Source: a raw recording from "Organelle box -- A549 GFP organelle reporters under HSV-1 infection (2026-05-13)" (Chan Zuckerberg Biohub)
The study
Live A549 human lung adenocarcinoma cells, each well carrying one GFP-tagged organelle marker, were left uninfected or given mCherry-tagged herpes simplex virus 1 (HSV-1) at MOI 3 and imaged on a spinning-disk confocal every 3 h.

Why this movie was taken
It is one of 15 infected fields (well B4) filmed with this marker, alongside 9 uninfected fields (well A4), in a collection covering several organelle markers; nobody chose it for what it shows. Four panels show one field. Top left: GFP-VPS35 (retromer / endosomes), maximum projection that may not span the whole cell depth. Top right: label-free phase, one plane. Bottom left: the virus's mCherry, a signal that fills infected cells, one plane. Bottom right: Hoechst (DNA), one plane. There are 8 frames, at 0, 3, 6, 9, 12, 15, 18 and 21 h after virus was added; 0.352 µm per pixel; no clock is printed. Cells can move, divide or detach unseen between frames. Fluorescence is shown at fixed contrast with gamma 0.7, and the brightest parts can saturate. Bleaching, drift and focus are uncorrected. Fields of one well may overlap and are not independent replicates.

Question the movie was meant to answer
Do the VPS35 signal, cell shape, nuclear DNA signal and viral mCherry change over 21 h after virus addition, and if so when and in which cells?

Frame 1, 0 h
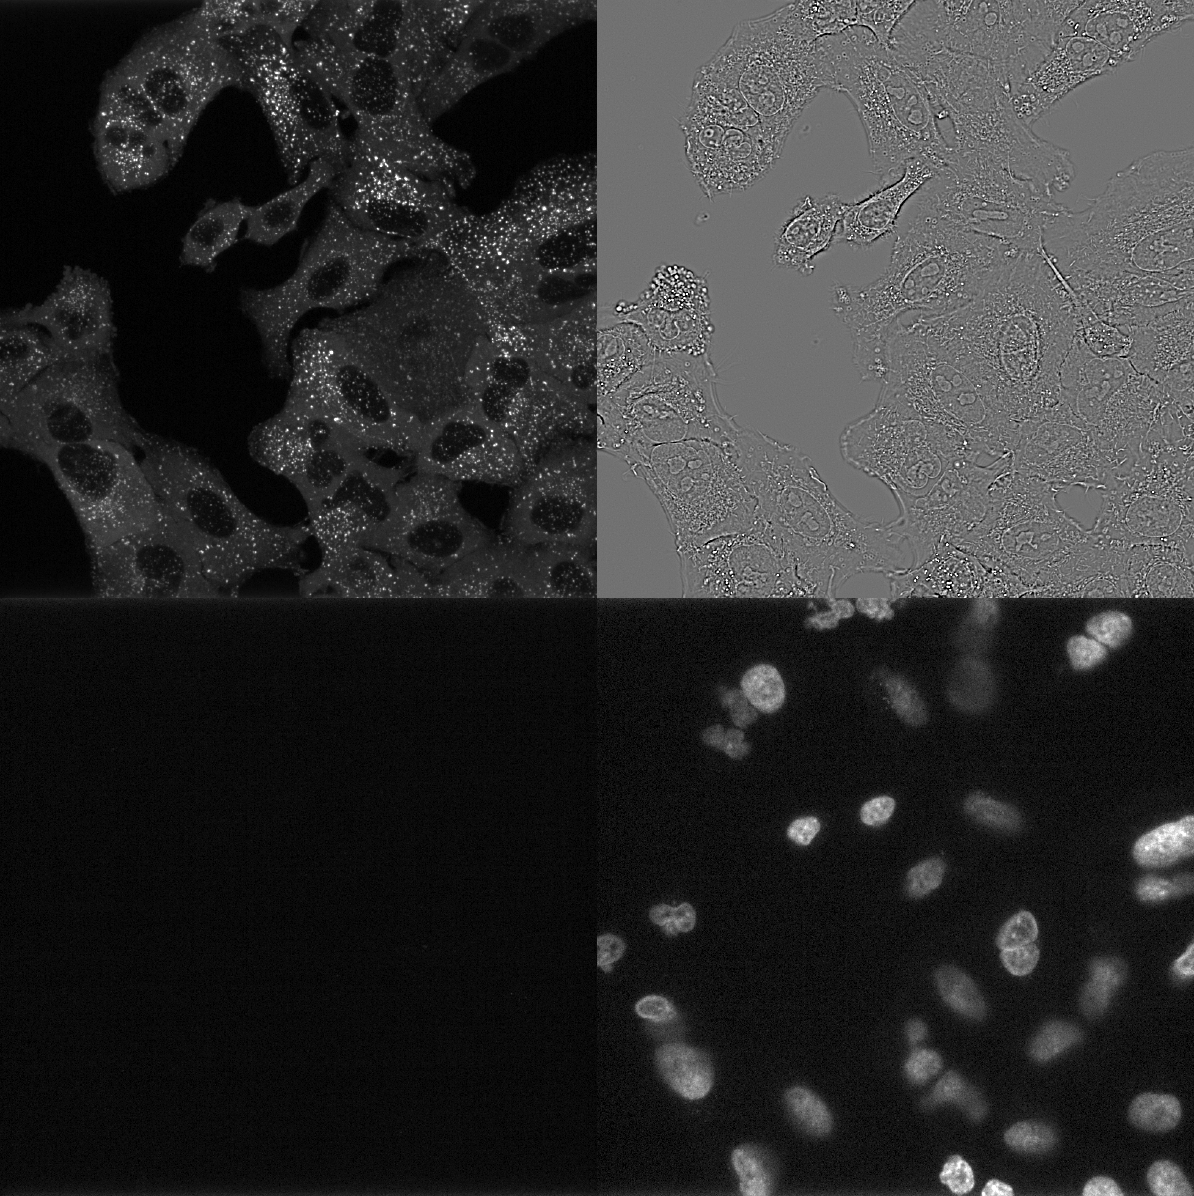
These A549 lung carcinoma cells carry GFP on VPS35, the core subunit of retromer. Retromer cycles between the cytosol and endosomes, where it sorts membrane proteins away from lysosomes and back to the trans-Golgi network or plasma membrane. Both pools show here: bright endosomal puncta over a dimmer cytosolic haze, with nuclei largely excluded. Puncta crowd beside the nucleus in several cells and scatter widely in others, and one large central cell is much dimmer, so reporter level and endosome distribution already vary before infection takes hold.

HSV-1 is known to deliver its genome to the nucleus, replicate there, and later acquire its final envelope from trans-Golgi or endosomal membranes. The experiment therefore asks whether retromer endosomes, nuclei and cell shape change as infection proceeds. At MOI 3, most cells should meet infectious virus if the titre holds for A549.

No cell yet shows viral mCherry, as expected before viral gene expression; this does not show which cells have taken up virus. The cells are mostly flat and spread in connected islands, with clear nucleoli. Some nuclei are already lobed or clustered and one cell at an island's edge is heavily vacuolated or blebbed, so such features cannot later be credited to the virus by default. Uneven Hoechst brightness partly reflects the single focal plane.

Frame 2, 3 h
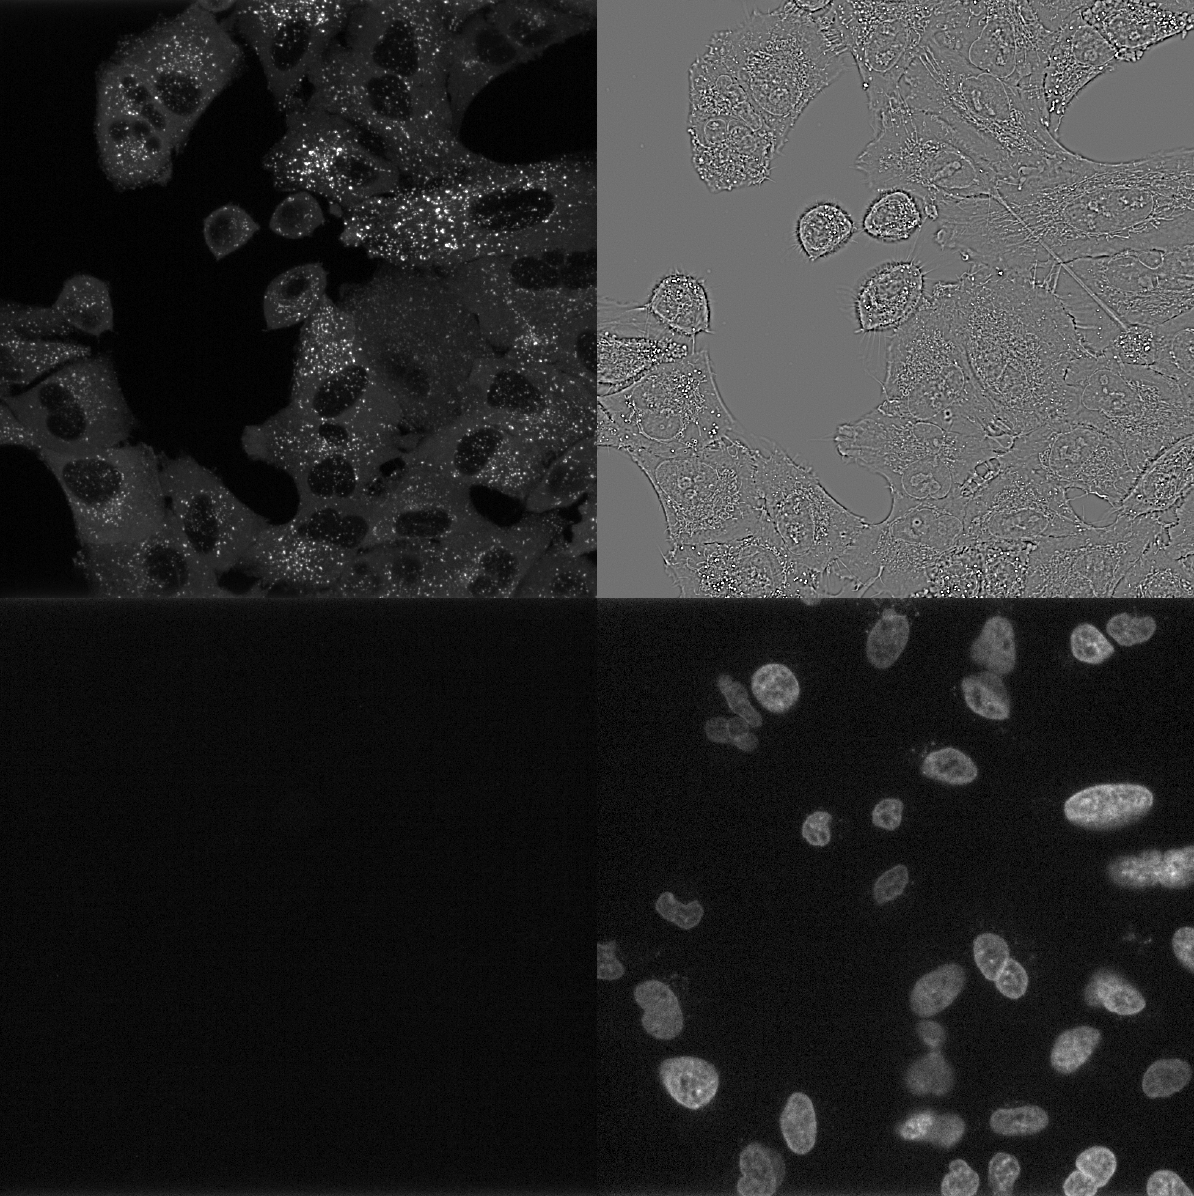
Several cells at the free edges of the islands have pulled in their margins, while most of the sheet stays spread. The two small neighbours in the gap have separated into compact, phase-bright cells, and a broader cell just below them has shrunk to an oval trailing thin fibres, probably retraction fibres that mark remaining adhesion. Their nuclei remain interphase-like, without condensed chromosomes, which argues against mitotic rounding. HSV-1 is known to loosen adhesion and remodel actin early, but ordinary retraction of poorly anchored edge cells, or handling stress, could do the same.

No viral mCherry is detectable. Infection may still be under way, since reporter expression and mCherry maturation take time.

VPS35 remains punctate in the spread cells, so retromer endosomes persist. The compact cells show fewer distinct puncta, though rounding may carry some beyond the projected depth. A strongly punctate cell has extended toward the gap, so cells are still migrating. Crisper chromatin detail probably reflects better focus.

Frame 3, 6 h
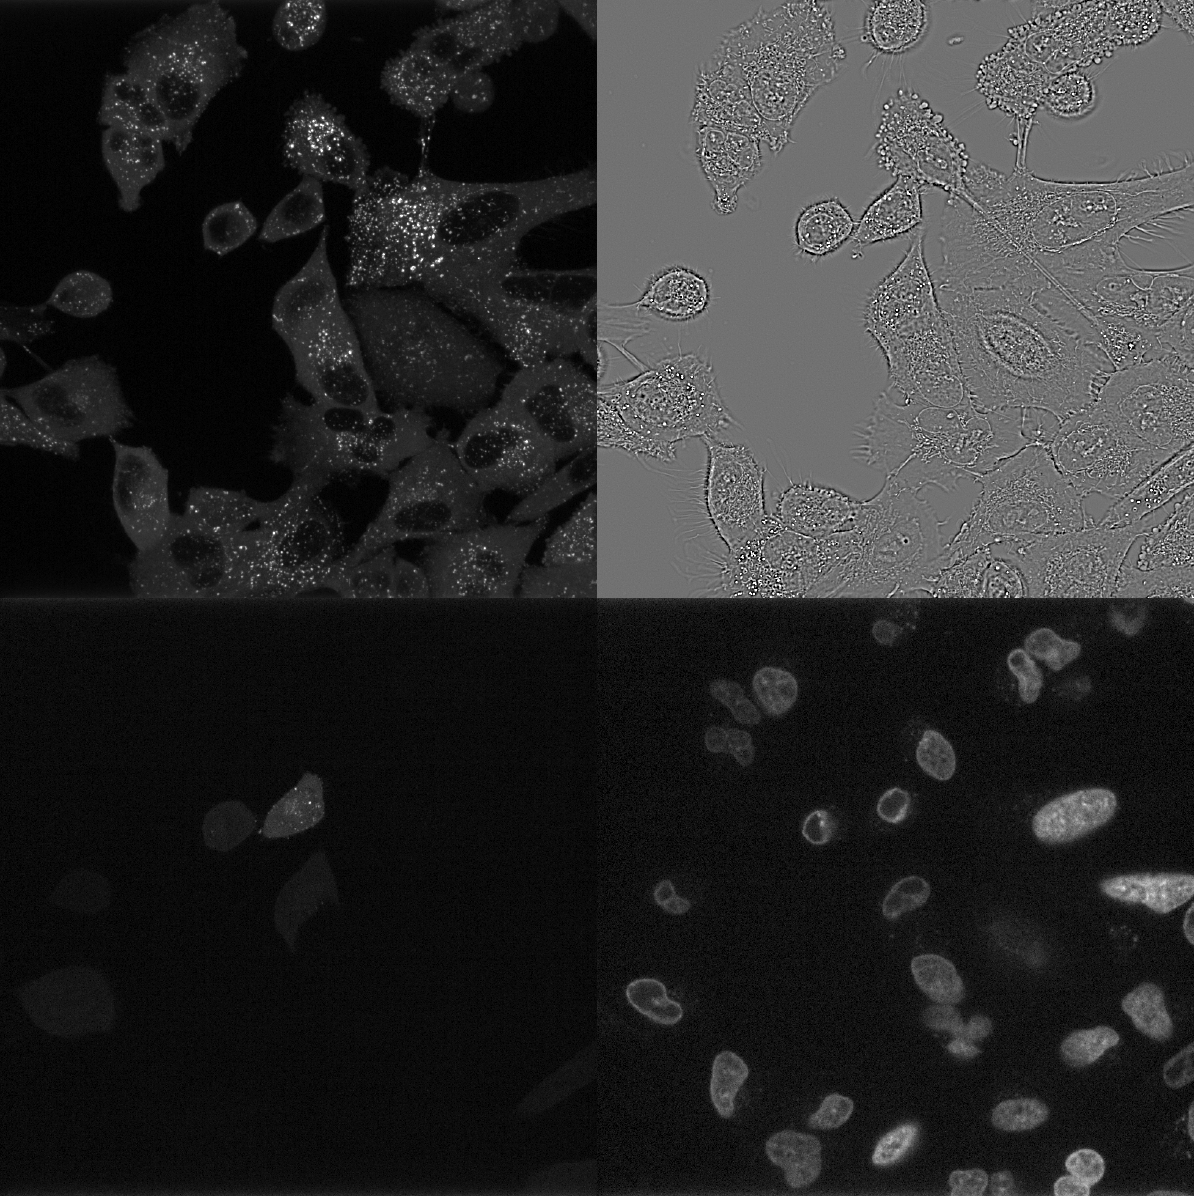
Viral gene expression has become detectable, and in the same cells the nucleus is being reorganised. mCherry now fills the two compact cells in the gap unequally, already with small dots in the brighter one, and is fainter in the oval cell below them, the rounded cell across the gap, a spread neighbour and at least one cell deeper in the sheet. In most of these nuclei Hoechst has shifted to a peripheral rim around a dark interior, as expected if growing viral replication compartments push host chromatin outward. A rimmed nucleus in the upper island has no visible mCherry, so margination may sometimes precede detectable reporter.

The sheet is breaking apart: cells covered about 69% of the field at 3 h and cover about 57% now, with many mCherry-negative cells contracting and blebbing along the new gaps. Uninfected cells filmed alongside keep spreading over these hours, so early infection or exposure to the inoculum is the likelier cause, although these are different wells. The gap cells retracted before they showed reporter, which fits this without proving it.

VPS35 is hazy with few puncta in the compact positive cells, but their puncta were already sparse at 3 h and have not thinned further, so rounding or early infection, rather than reporter onset, accompanies the change. Many negative cells remain strongly punctate.

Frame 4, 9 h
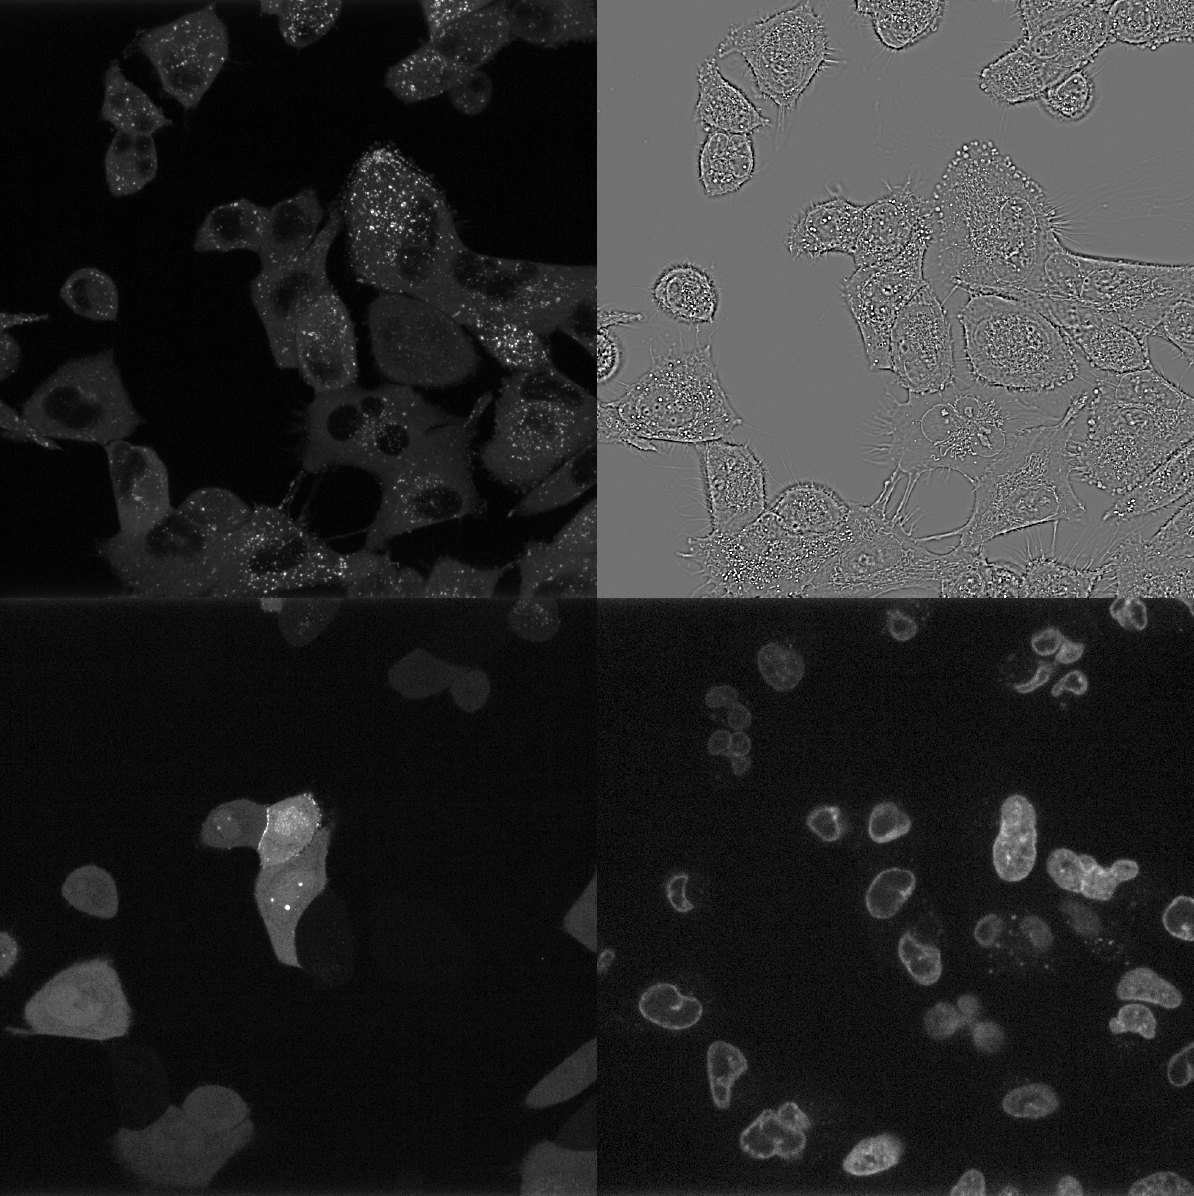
Viral gene expression has intensified in the first-positive cells and become detectable in more, rising from about a tenth to about a third of the cell area, probably because cells infected by the same inoculum progress at different rates; local spread is possible but not shown. The gap cells and spread neighbour now carry more mCherry, and reporter has appeared in lower-sheet cells and two upper-island cells. mCherry dots line one bright cell's contacts, where they could be particles. The few dots inside its neighbours fall within rimmed nuclei, which fits nuclear assembly sites or protein aggregates better than endocytosed particles.

Chromatin margination is spreading too. Upper-island nuclei have become rims or crescents, and the cell below the bright gap cells shows rimming with barely detectable mCherry, supporting margination near or before visible reporter.

The gap cells have flattened again and rejoined, so their early rounding was partly reversible. The large strongly punctate and large dim cells have instead contracted with little or no mCherry.

VPS35 remains hazy in most strongly positive cells, yet of the two newly positive upper-island cells one is punctate and the other, rounded, was already sparse in puncta when it lacked reporter at 6 h. Loss of puncta therefore need not follow reporter onset and may go with rounding.

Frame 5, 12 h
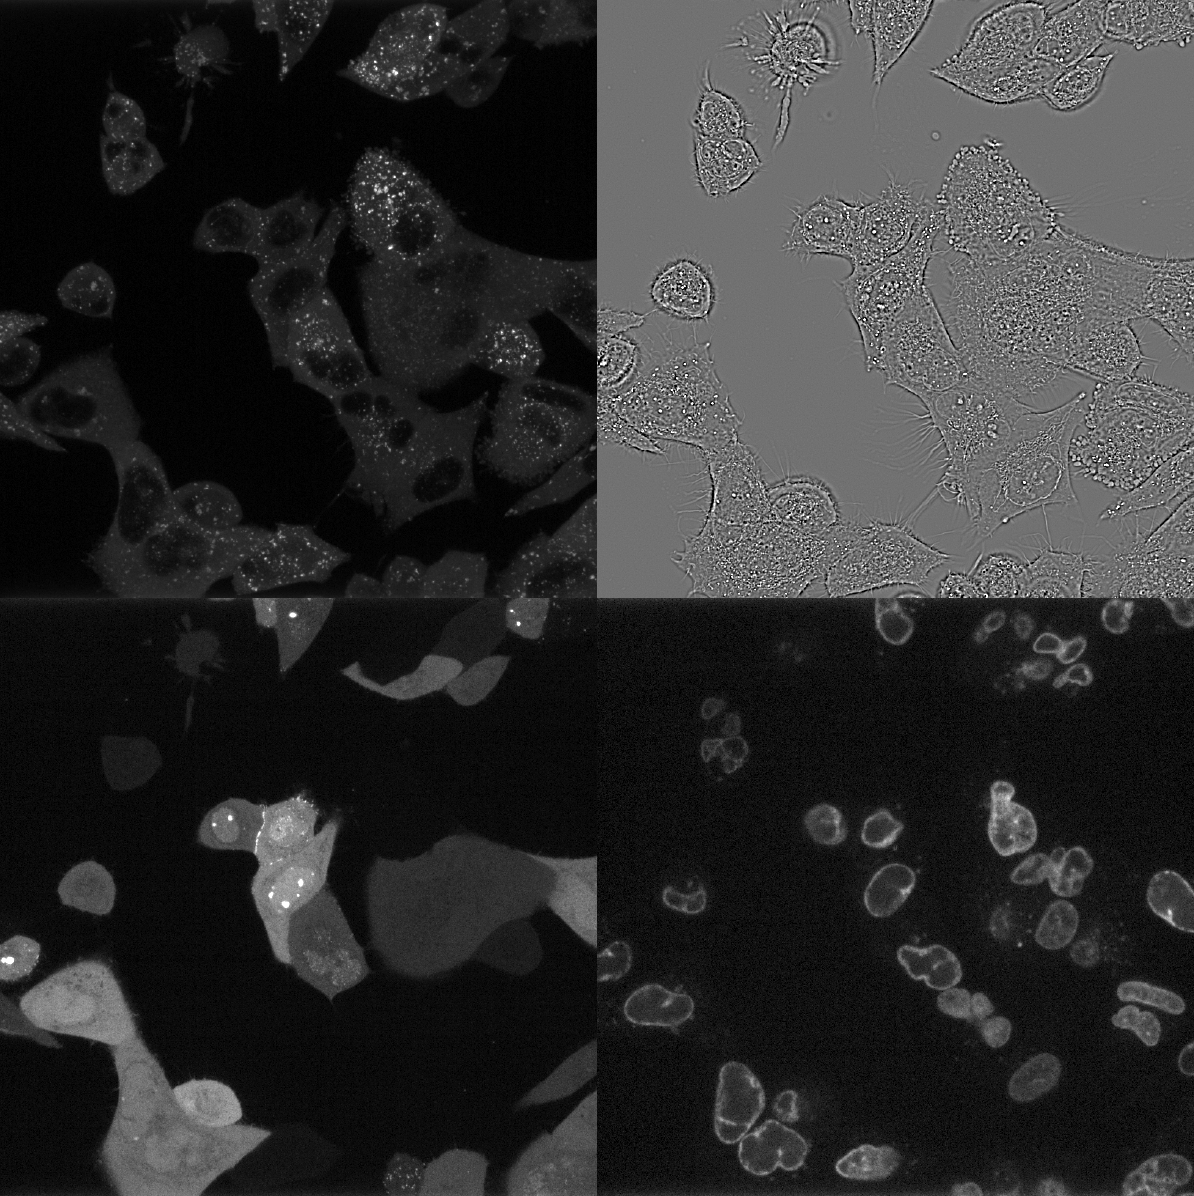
Infection is now moving into a later phase: viral protein builds up in nuclei, reporter fills about two thirds of the cell area, and some neighbours have probably fused. In the gap cells the nuclear mCherry foci have enlarged, covering nearly three times the area in the lower cell, whose nucleus is only slightly brighter than its cytoplasm overall. Below it, the newly positive cell carries granular mCherry matching its lobed, rimmed nucleus and has VPS35 gathering beside it.

The large dim cell has re-spread and lost its border with the neighbour above. At 9 h only the dim cell was faintly positive and its VPS35 haze was weaker; now mCherry and haze are nearly level across both former territories, which contain several nuclei. In the lower-left island a cell near background at 9 h now matches its positive neighbour. Such equalising within 3 h fits cytoplasmic mixing better than parallel expression. Some HSV-1 strains form syncytia through changes in the fusion protein gB [PMC10892784]; the strain here is not stated. Sharp steps persist at other contacts, so fusion is not general.

A previously spread upper cell has rounded, leaving retraction fibres, with only faint mCherry; its weak Hoechst may reflect leaving the focal plane.

VPS35 puncta persist in several positive cells, but across the field they have become sparser and coarser, unlike in uninfected fields. The large, strongly punctate cell remains without detectable mCherry.

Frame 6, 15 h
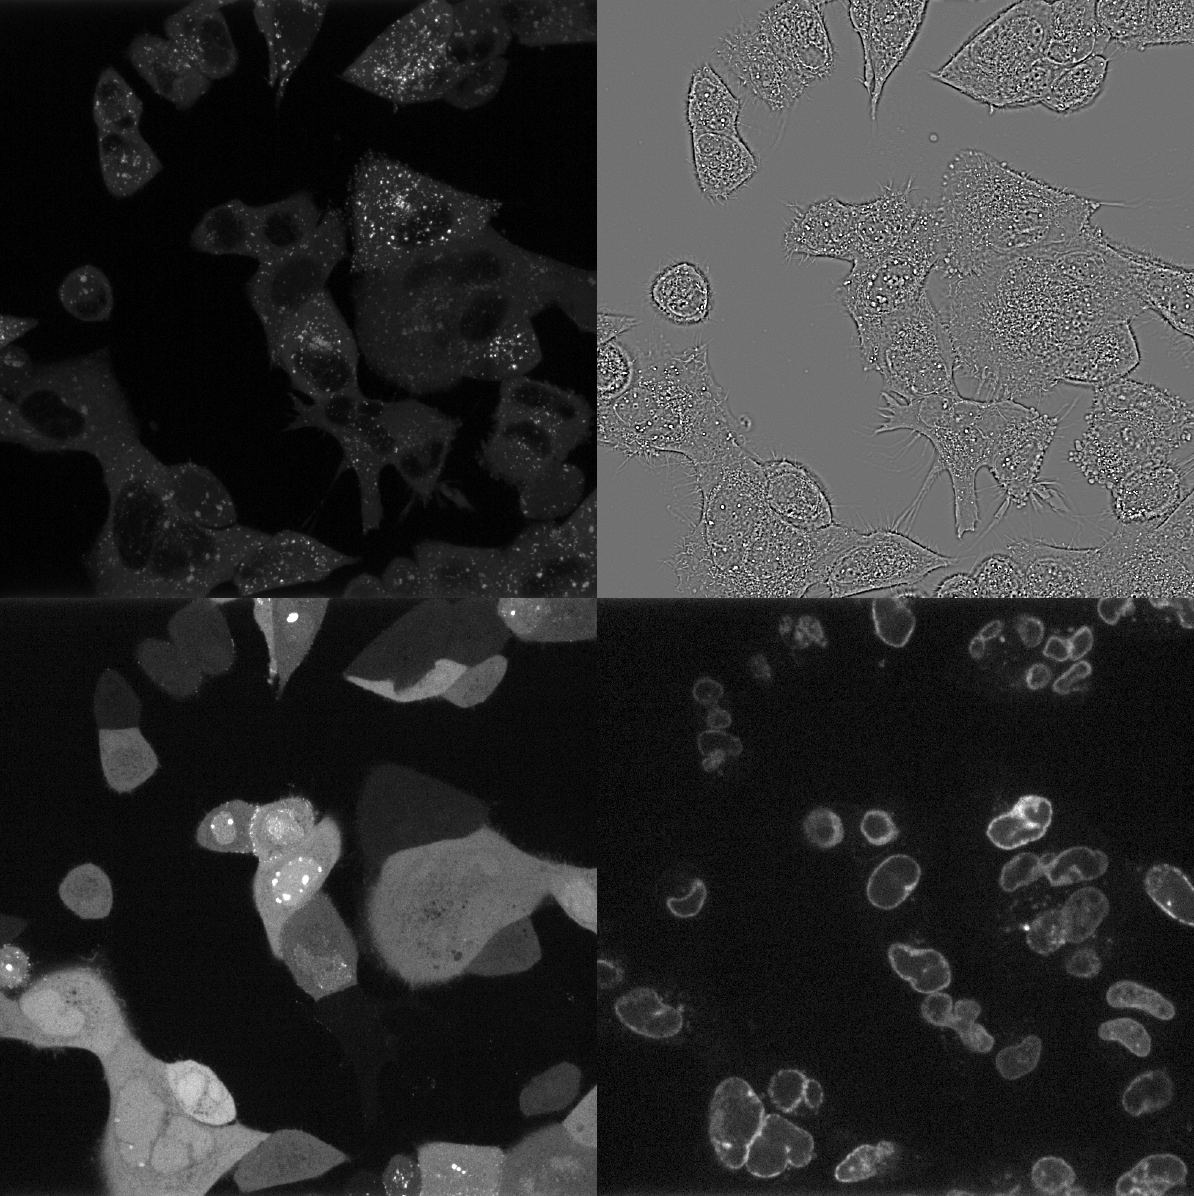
Infection now reaches most cells, filling about 86% of the cell area with reporter, each cell on its own schedule; a few, such as cells at the right island and beside the retracted cell, are still near background. mCherry has risen sharply in the large dim cell, in the lower cell of the upper pair and in the faint cell of the lower-left island. The large, strongly punctate cell has become faintly positive as its chromatin forms a clear rim. It keeps abundant VPS35 puncta, so retromer endosomes outlast margination and early reporter expression.

In the lower gap cell, where infection is further along, nuclear foci have enlarged with few additions, and the whole nucleus now carries about 1.5 times the cytoplasmic mCherry, as viral protein accumulates there. The adjoining granular cell's VPS35 cluster has tightened beside its rimmed nucleus, which could be endosomes regrouping or a change in cell thickness.

The cell below has drawn into arms with retraction fibres while its mCherry is barely detectable. The rounded upper cell has given way to two joined, spread profiles with matching faint mCherry and separate, unequal Hoechst bodies. Division of the rounded cell, perhaps abnormal, probably explains this; a neighbour's arrival cannot be excluded. A few mCherry dots already mark their margins.

The large merged territory stays evenly filled, while sharp mCherry steps at its other contacts argue against widespread fusion. In the lower-left island two rimmed nuclei now abut within even mCherry.

